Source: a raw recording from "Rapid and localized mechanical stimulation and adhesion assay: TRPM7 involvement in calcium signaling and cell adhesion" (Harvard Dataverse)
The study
The authors vibrate a glass probe on a soft gel beside human umbilical vein endothelial cells (HUVECs) and record intracellular calcium. One series varies the gel coating; another compares TRPM7 siRNA with non-targeting siRNA.

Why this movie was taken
It is one of many single-field recordings made to compare conditions, not chosen as an example. It belongs to the coating series: 20 kPa polyacrylamide with 5% of the normal fibronectin and no crosslinker (file label FN, read as "Low Fn"), no siRNA, 37 C. Left: DIC. Right: same field, YPet/ECFP ratio of the Cameleon calcium sensor (higher = more calcium), log colour scale: blue <=1.5, cyan 2.0, green 2.7, yellow 3.7, red >=5. Brightness follows sensor fluorescence; colour in dim areas is unreliable. 40x widefield; pixel size about 0.4 µm (inferred). 17 unevenly spaced frames at 0, 30, 60, 90, 120, 223, 228, 238, 248, 258, 268, 278, 288, 298, 308, 338, 368 s. The stimulus fell in the pause between frames 5 and 6: the probe was set about 6 µm from the cell edge, briefly vibrated (about 207 Hz) and lifted. The vibration is not filmed and the probe position is not logged. Channels were smoothed, background-subtracted and aligned; no bleach or drift correction.

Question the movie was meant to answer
Does the calcium ratio in the cell differ before and after the vibration on this coating, and if so where and when?

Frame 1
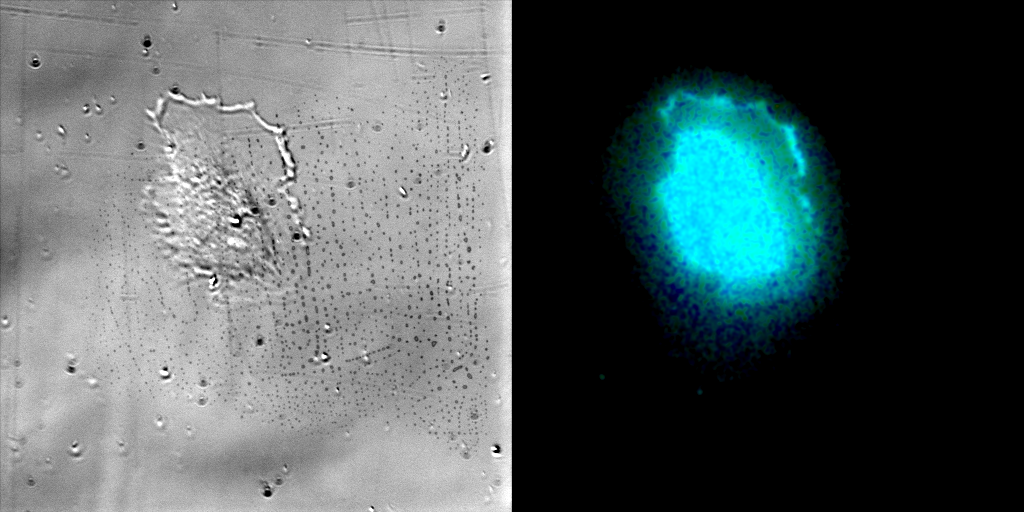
A single endothelial cell is resting on a soft gel that offers it few fibronectin anchors. A thin lamella fans out from a thick, granular body and ends in a ridged, scalloped margin, probably actin-driven ruffles folding upward. The sensor is also bright along this margin, as expected where folded membrane holds more cytoplasm. The short spikes along the neighbouring flank may be retraction fibres or small adhesions. One frame cannot tell whether the ruffled margin is advancing or withdrawing, since edges that fail to anchor also ruffle.

Endothelial cells generally keep cytosolic calcium near 100 nM by pumping it out of the cell and into the endoplasmic reticulum. Force carried through fibronectin, integrins and actin can open mechanosensitive channels, and the entering calcium can trigger store release. TRPM7 is the candidate channel tested elsewhere in this study. Here the vibration will strain the gel beside the cell; sparse, uncrosslinked fibronectin might slip or detach, passing on less force.

Cameleon reports calcium through FRET when calmodulin binds it. Its ratio is close to 2 and nearly even across the body, with no hot spot or wave. It is 2-3% higher over a smooth oval that holds a bright, nucleolus-like spot, away from the ruffles; this is probably the nucleus. The pattern fits an unstimulated baseline, though one frame cannot show that it is steady. The dim surround is mostly out-of-focus light and says little about calcium in the thin lamella.

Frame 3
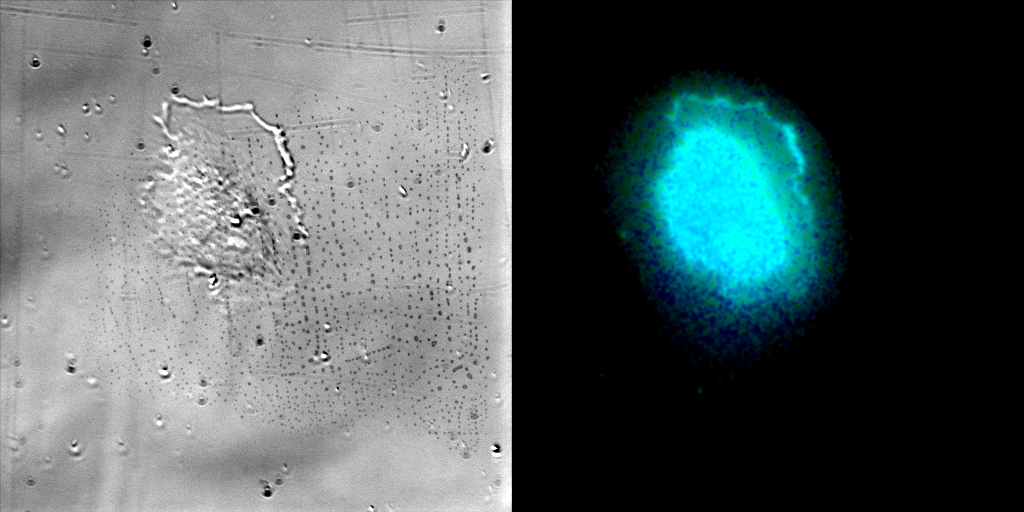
The cell is holding its calcium steady while its edge keeps remodelling. Across three pre-stimulus frames (about 60 s by the recording's schedule), the Cameleon ratio in the body stays at 1.99 to within 1%, with no spike or travelling wave. Calcium entry and leak from stores are therefore probably balanced by pumping, although brief transients could fall between frames. The 2-3% excess over the probable nucleus persists, so it looks like a standing feature of that region, perhaps of its thickness or background, rather than a calcium event.

The ruffled margin is giving ground. One corner has drawn in by roughly 3-4 µm, and the side ridge slides inward by about 1 µm while the crest between them stays put. Weak anchorage probably lets actin flow and contraction pull the folded membrane back. The spikes along the neighbouring flank become rounder lobes without retreating. Such remodelling is evidently possible here without a detectable cell-wide calcium rise.

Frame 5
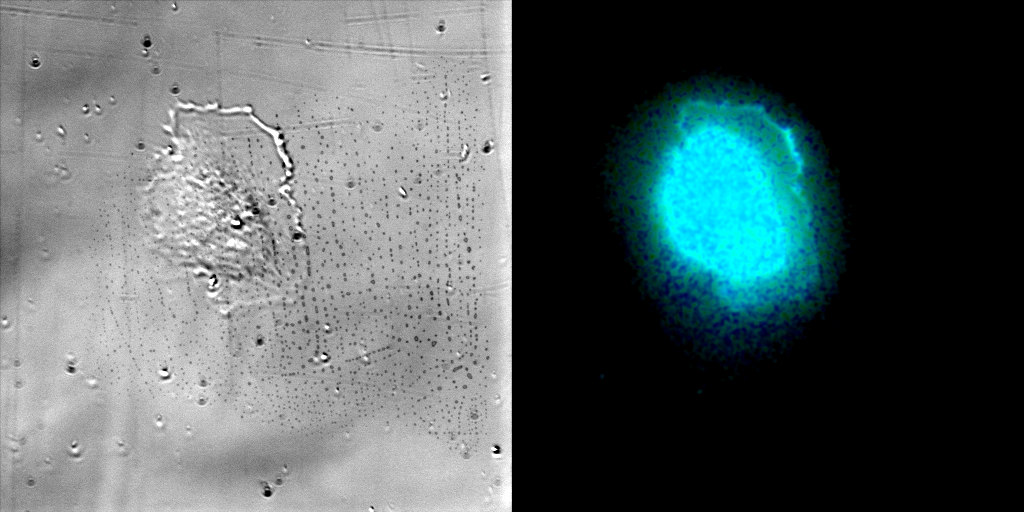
The cell is shifting where it protrudes while its calcium stays at rest. The thin sheet at the end away from the ruffles spreads outward by about 1 µm, its border becoming clearer and a small fold curling at its corner, and the sensor extends there in a faint lobe. The flank beside the ruffles also advances by about 1 µm as its spikes merge into a rounded edge. Meanwhile the ruffled margin draws back by about another 1 µm and its folds smooth into a more even ridge. Actin assembly probably drives the spreading edges, with the ruffled margin folding back where sparse fibronectin gives little grip. The ruffles therefore mark a withdrawing edge, not a leading one.

The body's Cameleon ratio remains near 2, with differences no larger than frame-to-frame flicker and no focus at the spreading sheet. This is the last frame before the vibration (120 s by the schedule), so five samples now support a quiet baseline. Later edge movement alone could not be credited to the stimulus, because the edge was already remodelling.

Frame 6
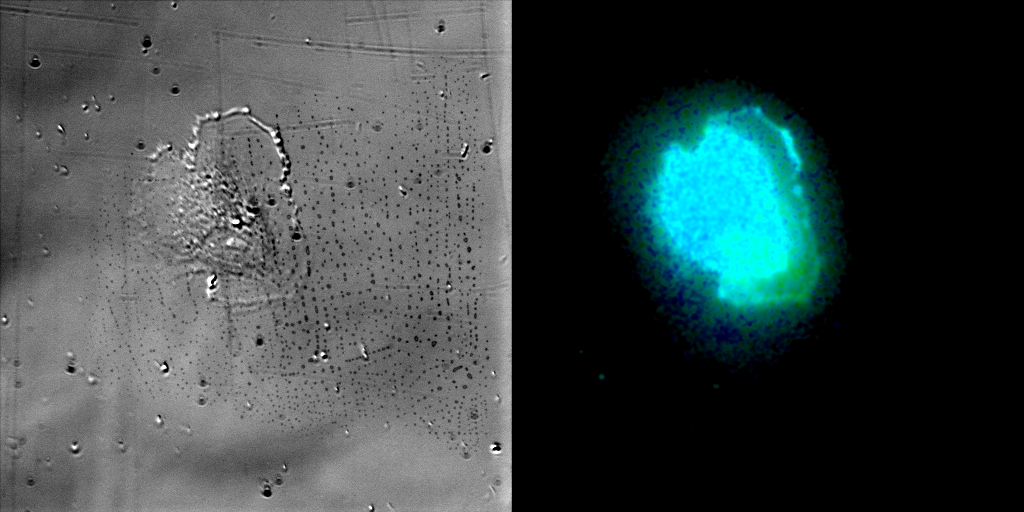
Calcium is raised at one end of the cell in the first frame after the vibration (about 223 s by the schedule). The Cameleon ratio in the thin sheet away from the main ruffles averages 2.15, up from about 1.95, and reaches roughly 2.4 near its outer border. The adjoining end of the body rises only 2-3%, and the rest stays near 1.98, so this is not a cell-wide spike. The sheet rise is far outside baseline flicker, though dim signal makes its exact size less secure. Local channel entry, perhaps with store release, could sustain such a gradient while pumps limit its spread. In HUVECs on vibrated, fully coated gels most responses were global, and blocking phospholipase C or emptying the stores left mainly local ones near the probe (PMC3203865); a local rise here could mean entry with little store amplification. It could also be the remnant of a larger response missed in the pause. A change of focus could contribute, and the unlogged probe position prevents tying the site to the force.

One corner of the ruffled margin has withdrawn by about 15 µm, leaving a notch at the end opposite the calcium rise. Contraction or detachment is plausible; the average rate is faster than before the pause, but retraction had begun before stimulation. The neighbouring flank has become a smooth, thin lamella.

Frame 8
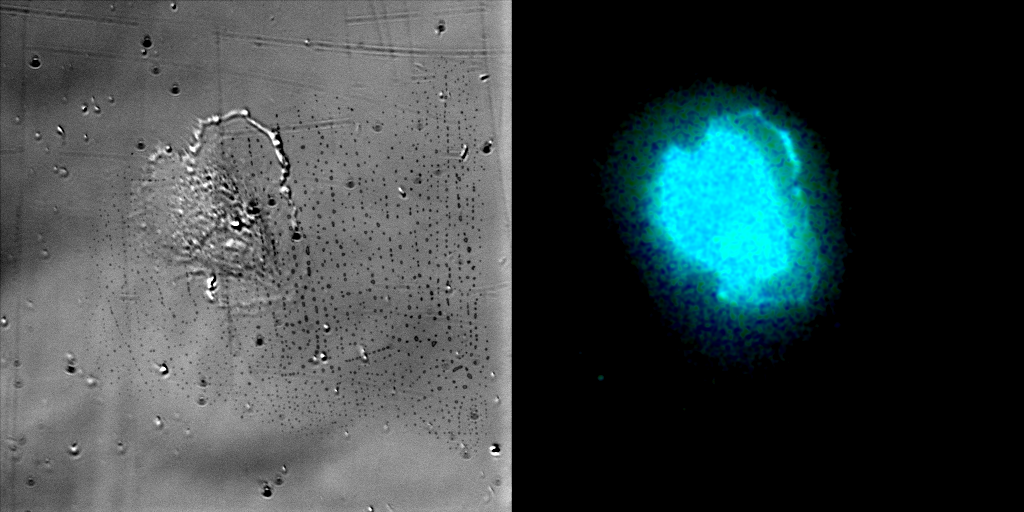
The cell is clearing the calcium that was raised at its end away from the main ruffles. The Cameleon ratio in the thin sheet falls from 2.15 to 2.08 in 5 s and is back at 1.96 by 238 s, while the adjoining body declines more modestly. The slight excess left in the body lies over the probable nucleus and resembles the difference present before the vibration. The rest of the cell stays near 2, with no wave crossing it.

This decline strengthens the reading of a local transient already decaying in the first post-stimulus frame, its onset and peak lost in the pause. The sheet keeps its outline and nearly all its sensor brightness as its ratio falls, so a change in spread area, thickness or focus is a weak explanation. Plasma-membrane pumps, uptake into the endoplasmic reticulum and dilution into the body probably share the clearance; a thin sheet has much membrane for its volume.

The ruffled margin keeps withdrawing over these 15 s, by about 1 µm at its crest and 1.5 µm at the notch. It moves inward while calcium falls at the other end, so no matching local calcium signal is seen beside it.

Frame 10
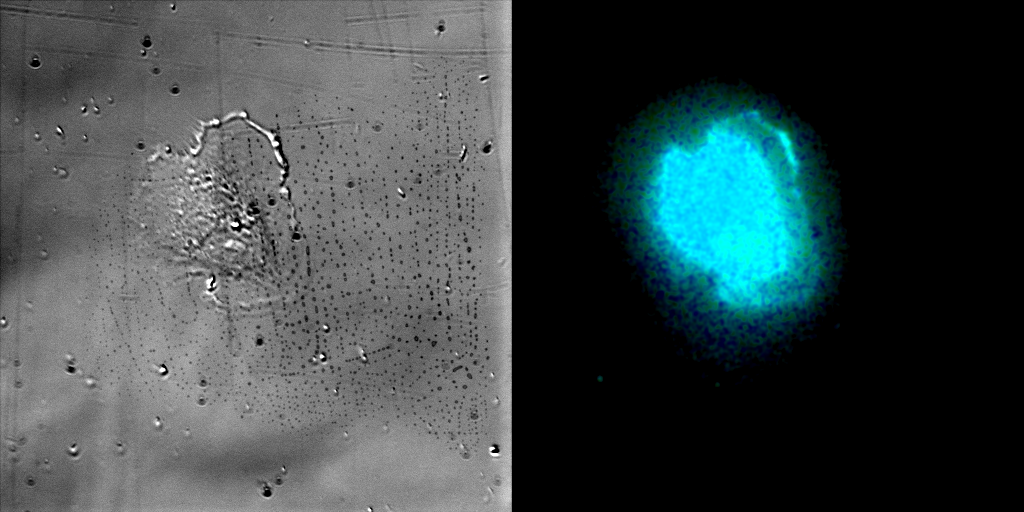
The cell has settled back near its resting calcium level. Over these two steps, about 20 s by the schedule, the Cameleon ratio stays close to 2 across the body and thin sheet. The end away from the ruffles looks 1-2% higher partway through, but this does not spread and is gone in the next frame, so it is not a clear second response. With the earlier local rise gone, entry and pumping are probably balanced again. The small excess that remains sits over the probable nucleus as it did before the vibration, supporting a standing difference rather than slowly clearing calcium.

The large ruffle persists but keeps sliding inward, by just under 1 µm, and its small folds along the adjoining flank become fainter as actin probably turns over. Fine spikes now point outward from its flank beside the notch, probably retraction fibres left as the membrane backs away from remaining adhesions. At the opposite end, a fold runs out along the corner of the thin sheet, whose overall outline barely moves. Slow withdrawal at one end is thus not progressing into wholesale contraction.

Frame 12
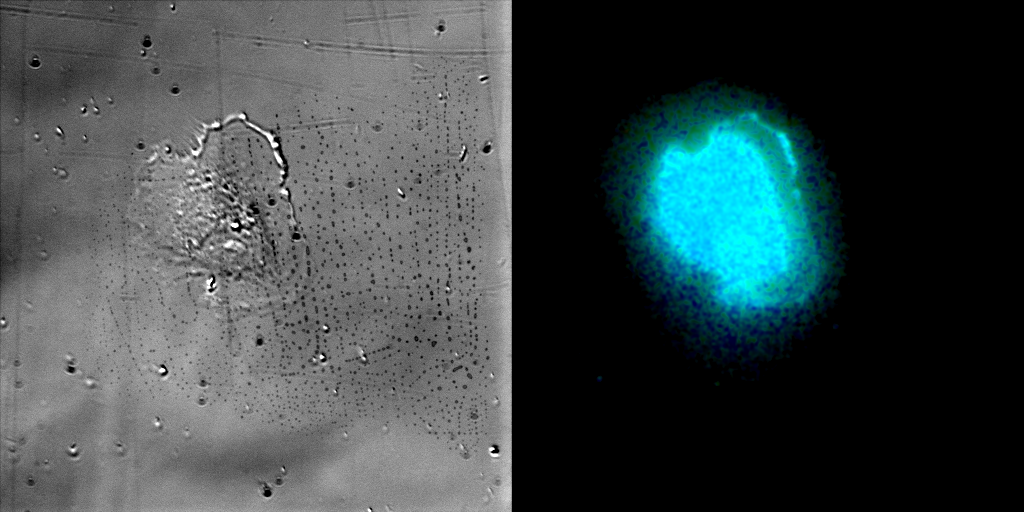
The cell is holding its resting calcium level while its margins continue slow remodelling. The Cameleon ratio stays near 2 through both steps, about 20 s by the schedule. The end away from the ruffles looks slightly higher midway, then eases back: the same small flicker as before, with no spread into the body. About 55 s after the first post-stimulus frame, no delayed wave or oscillation has been sampled, so any response here was probably brief and local.

The ruffle's crest withdraws by a little under 1 µm more. The notch beside it becomes rounder and clearer as sensor signal leaves it, and the fine spikes fringing the adjoining ridge persist. They are probably retraction fibres, left where the membrane withdraws from remaining adhesions, though short filopodia would look similar. At the opposite end, the fold along the sheet's corner breaks up and its DIC border becomes less distinct while the sensor still fills the sheet, so the lifted membrane has probably settled back. Because calcium stays flat, these local edge changes need no new cell-wide calcium signal.

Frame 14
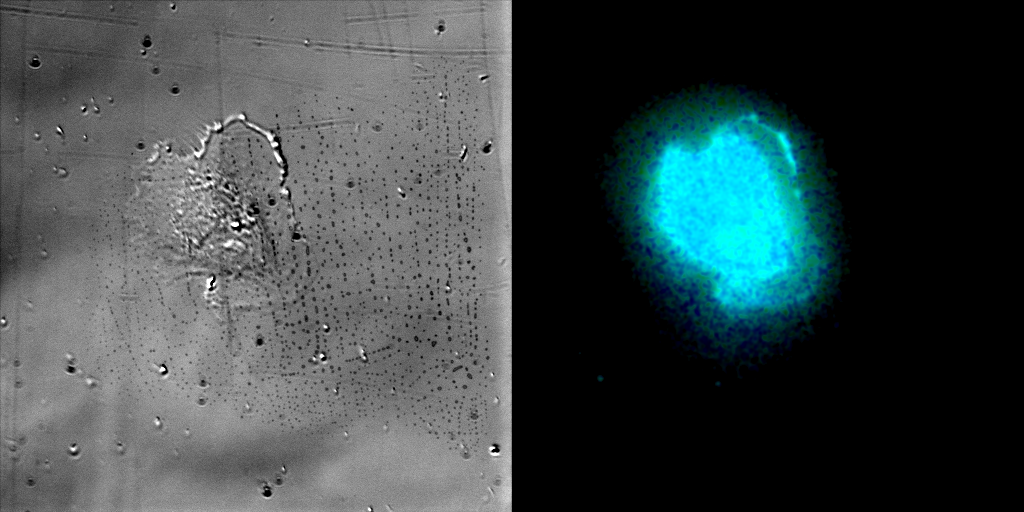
The cell is refolding its edge at the end away from the main ruffles while calcium stays near rest. Over these two steps, about 20 s by the schedule, a small fold reappears in DIC at the corner of the thin sheet, where an earlier one had settled, and the sensor lobe there takes on a sharper corner. The sheet is probably lifting there as actin pushes against few fibronectin anchors, rather than simply advancing; a slight focus change could also sharpen it. Its return to the same place suggests a weakly held stretch of edge that lifts and settles repeatedly.

The body's Cameleon ratio stays near 2. The adjoining end looks marginally higher in the last frame, but this is within the earlier flicker and does not spread, so it is not a second response. The lobe also keeps a near-resting ratio and nearly constant sensor brightness, so neither calcium nor the amount of cytoplasm there has clearly changed.

The notch persists with its spikes, and the main ruffle nearly holds its place, slipping inward by less than half a micrometre. With calcium sampled every 10 s, a brief local signal could still be missed.

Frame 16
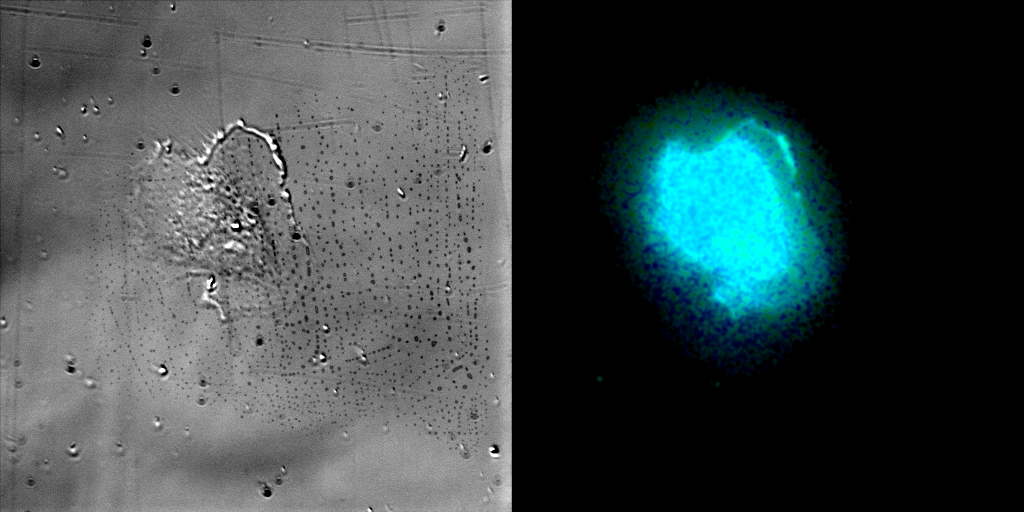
The cell is pulling in its ruffled margin and folding up its opposite edge while its calcium stays near rest. Most of the change comes in the second, longer step (about 30 s by the schedule). The main ruffle's flank beside the notch draws inward by nearly 3 µm in that step, faster than over the preceding minute, and smooths, leaving fine spikes outside the new edge. Their position supports the reading of retraction fibres over filopodia, with membrane tethers probably still held by a few fibronectin contacts.

At the opposite end, the small fold grows into a sharp, curved ridge, and the sensor lobe along it becomes pointed. The sensor border of the sheet does not retreat, so this end is folding rather than withdrawing. Its edge has probably lifted and curled at the corner, where actin flow outpulls weak anchorage, while the rest of the sheet stays spread.

The Cameleon ratio near this end changes by no more than 1% in either step, within earlier flicker. About 115 s after the first post-stimulus frame, this late retraction has no sampled calcium rise to accompany it, and similar edge withdrawal preceded the vibration.

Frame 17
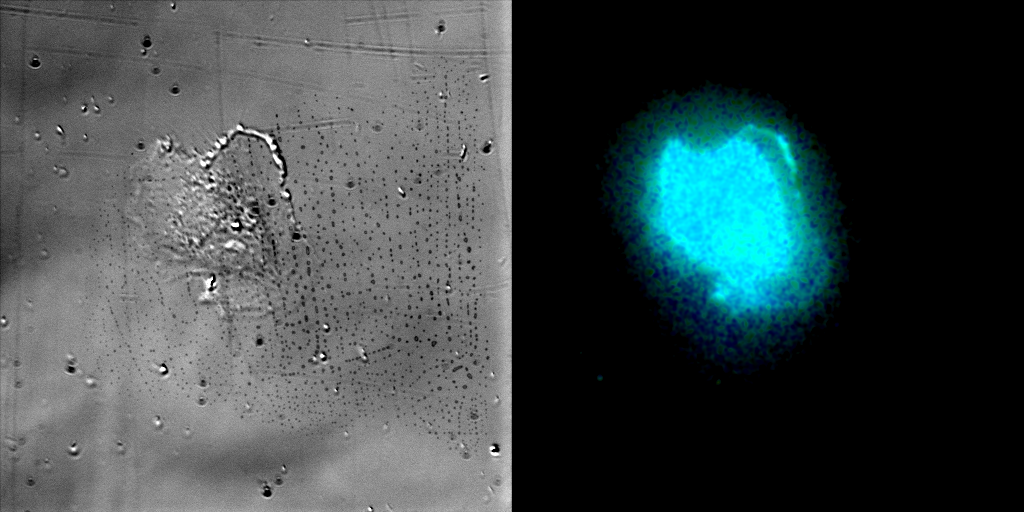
The cell is relaxing the fold at its end away from the main ruffles, still with calcium near rest. Over this last 30 s by the schedule, the curved ridge shrinks back to the compact knot at its base. A faint sheet border shows beside it in DIC, and the sensor lobe loses its point and broadens. The lifted membrane has probably flattened back or been resorbed as actin turned over. The main ruffle persists, but its flank beside the notch draws in by about another 2 µm. That flank becomes beaded again and its outer spikes fade, as tethers releasing or retracting might produce.

The Cameleon ratio stays near 2, with the usual slight excess over the probable nucleus and no late response 145 s after the first post-stimulus frame. The recording therefore supports a modest, local calcium rise after vibration that cleared within about 15 s of first being seen. The missed peak, unlogged probe position and single cell leave its full size, its link to the force and any effect of sparse fibronectin unresolved.

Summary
An endothelial cell balances calcium leak and entry against pumping. It also grips fibronectin through integrins while actin reshapes its edge, and force through this linkage can open channels. Times follow the recording schedule; distances assume about 0.4 µm per pixel.

From 0 to 120 s, the Cameleon ratio in the body stayed within 1% of 1.99 while the ruffled margin drew back and the opposite sheet and one flank crept outward. At 223 s, the first frame after vibration, that sheet averaged 2.15, up from about 1.95, with a local maximum near 2.4; the adjoining body rose 2-3%. The sheet read 2.08 at 228 s and 1.96 at 238 s, probably through pumping and dilution, and no later response was sampled up to 368 s.

The edge kept remodelling at resting calcium. A notch beside the main ruffle, present at 223 s, persisted, and retraction fibres probably appeared there. The corner of the opposite sheet folded up and settled more than once. In fish keratocytes, low adhesion gives faster retrograde actin flow and more variable protrusion and retraction (PMC3086868); sparse anchorage may act similarly here, but this movie cannot test that.

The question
The movie answers this largely, for one cell. Five frames from 0 to 120 s give a quiet baseline. At 223 s the ratio is about 10% higher in the thin sheet, and slightly higher in the adjoining body, at the end away from the main ruffles. The rise is mostly gone by 238 s, and the far part of the body does not rise. A small, local, brief response is therefore well supported, whereas a sustained cell-wide rise is absent from 223 s onward. The sheet's sensor brightness stays nearly constant while its ratio falls, so focus or thickness is an unlikely cause.

Other recordings of the archive place it. Three more low-fibronectin cells also responded first on the same side of the field, two of them locally and one more widely; a fully coated and an uncoated cell showed larger rises. The shared side suggests that the probe was placed there. In earlier work on fully coated gels most responses were global, and blocking phospholipase C or emptying the stores left mainly local ones (PMC3203865).

The 103 s gap hides onset and peak, so a larger or cell-wide transient could have been missed. The unlogged probe position and the lack of an unvibrated control leave the cause unproven. A few cells cannot show a coating effect.

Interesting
1. The ruffled margin withdrew over the whole movie, starting before vibration: about 4-9 µm along its ridge and far more at one corner, while the neighbouring flank advanced a few micrometres. The ruffles thus mark a retreating edge. The withdrawal is clear; weak adhesion as its cause is a guess. Kymographs with actin and paxillin markers, across fibronectin densities and without the probe, would test it.

2. The corner of the opposite sheet folded by 120 s, at 248-258 s and again from 298 to 338 s, settling afterwards, with the later folds at a near-resting ratio. Actin flow may repeatedly lift weakly held membrane without a large calcium signal. I am moderately sure of the folding, less of its mechanism. Fast confocal imaging with membrane-targeted calcium and actin sensors, plus Arp2/3 or myosin inhibition, would separate lifting, contraction and focus.

3. The body kept a 2-4% ratio excess before and after vibration, over an oval that is probably the nucleus. In migrating cells calcium can be higher at the rear (PMC8158756), but here the match to the oval, and the ruffled margin retreating at the other end, argue against a polarity gradient. A nuclear calcium difference, thickness or background remain possible. A calcium-insensitive FRET control and a nuclear marker would help.

